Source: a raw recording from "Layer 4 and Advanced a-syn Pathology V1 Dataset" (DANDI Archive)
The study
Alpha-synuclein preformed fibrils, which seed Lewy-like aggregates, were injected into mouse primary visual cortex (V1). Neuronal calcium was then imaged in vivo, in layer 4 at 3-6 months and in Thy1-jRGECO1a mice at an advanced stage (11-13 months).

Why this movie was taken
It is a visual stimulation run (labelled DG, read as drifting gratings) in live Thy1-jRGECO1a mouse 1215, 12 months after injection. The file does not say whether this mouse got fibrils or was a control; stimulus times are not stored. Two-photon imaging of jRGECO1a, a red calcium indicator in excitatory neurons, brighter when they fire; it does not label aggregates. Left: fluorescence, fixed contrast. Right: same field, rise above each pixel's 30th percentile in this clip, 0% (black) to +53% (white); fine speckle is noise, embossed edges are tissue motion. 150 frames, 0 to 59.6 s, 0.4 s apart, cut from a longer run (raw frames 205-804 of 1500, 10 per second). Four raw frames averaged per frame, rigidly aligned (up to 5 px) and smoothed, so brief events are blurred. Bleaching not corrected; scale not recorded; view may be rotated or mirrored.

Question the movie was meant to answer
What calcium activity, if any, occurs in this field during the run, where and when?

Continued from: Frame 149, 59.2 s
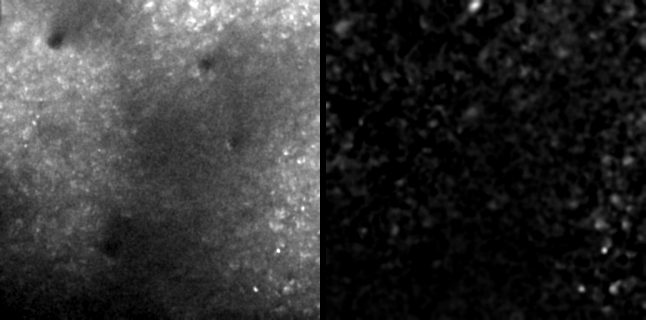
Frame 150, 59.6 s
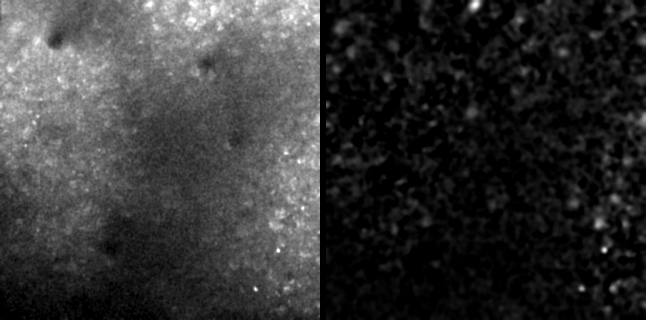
The final 0.4 s adds a new bout without ending the current one. The neuron at the right border, barely raised at 59.2 s, is now one of the strongest signals, so it has probably just fired. The border cuts this cell off, so a small sideways shift could contribute, but it has brightened here many times in multiples of about 4 s. An upper-right soma, a small lower-right soma and the one in the dim zone strengthen slightly in place, which could mean calcium is still entering. The upper-border neuron stays strongly raised. Two neighbouring lower-right somata are weaker while others nearby hold steady, so that group is not ending its activity together, as expected if the cells share some input but spike separately.

Over the clip, somatic activity is sparse: brief bouts pass between scattered neurons, with small overlaps. Much of it keeps time with a cycle of about 4 s, which also appears as a field-wide rise and fall in diffuse fluorescence, probably neuropil calcium, and the largest diffuse rise peaks at 23.2 s during the depth shift. A cycle this regular suggests the gratings as driver, but without stimulus times or group identity the clip cannot prove that, test tuning or show whether synuclein pathology altered it.

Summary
Spikes in these visual cortex excitatory neurons let calcium in, jRGECO1a brightens, and the signal fades as pumps and buffers clear the calcium. Over 59.6 s scattered neurons fired brief bouts, with most somata near baseline at any moment, but much of the timing followed a cycle of about 4 s. A right-edge cell rose near 0, 3.6, 7.4, 15.4, 31.6, 35.4, 43.6, 47.4 and 59.6 s. The soma beside the lower vessel fired at other points of the cycle, near 4.8, 8.4, 24.0, 28.8, 36.8, 41.6, 48.0, 52.4 and 54.4 s. Left-hand groups overlapped at 9.2-12.0 s, and an upper-right neuron stayed active, with dips, from 13.2 to 19.6 s. Diffuse fluorescence rose and fell with a similar spacing, by roughly 5-15%. From 21.2 to 24.4 s the tissue shifted in depth and settled in a new plane, so the many new bright bodies then were not demonstrably firing; yet diffuse fluorescence also rose about 40% from 20.4 to 23.2 s across bright and dim tissue alike, and stayed raised to 27.6 s. Small overlaps followed at 26.4, 28.8, 35.6, 39.6, 43.2 and 47.6 s.

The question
The movie answers this partly. Calcium activity does occur: sparse, brief somatic transients over the whole field, including its dim zone, plus a field-wide diffuse signal that is probably neuropil calcium. The best somatic evidence is compact signals that rise and fall in place while fine structure is steady: 3.6, 7.2, 15.2, 18.4-20.4, 26.4-28.8, 36.4-39.6, 43.2 and 47.2-47.6 s. The diffuse dips take the same fraction of bright and dim tissue while the steadiest grain keeps its own brightness, which argues against stray light or a detector change. The 4 s timing also appears in three other grating runs of the dataset and is absent from two spontaneous runs, one of them in this mouse, so grating drive is likely. Without stimulus times and group identity, single bouts cannot be assigned to gratings, nor any effect of synuclein shown.

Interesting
First, different neurons take different points of one 4 s cycle. The right-edge and upper-border cells fire near the diffuse peaks, the soma beside the lower vessel near the troughs. Responses to different gratings, or to grating onset and offset, could explain this. I am fairly confident of the rhythm, less of its cause. Traces aligned to grating times would test it.

Second, the rise at 21.2-24.4 s may combine movement, arousal and a real increase in neuropil calcium. The depth shift is clear and the even rise is measured; its neuropil origin is likely, because the signal stays raised after the new plane is steady, but the resting brightness of the plane at 23.2 s is unknown. The behavioural link is a guess. Running and pupil records with a calcium-independent reference label would separate them.

Third, the tissue never returned to its first plane: cells seen before 21 s and after 24.4 s are partly different. Bright grains at the lower right, much clearer afterward, may be lysosomal indicator brought into focus by this lasting drift. Drift is well supported, identity uncertain; a depth stack and lysosome staining would test both.

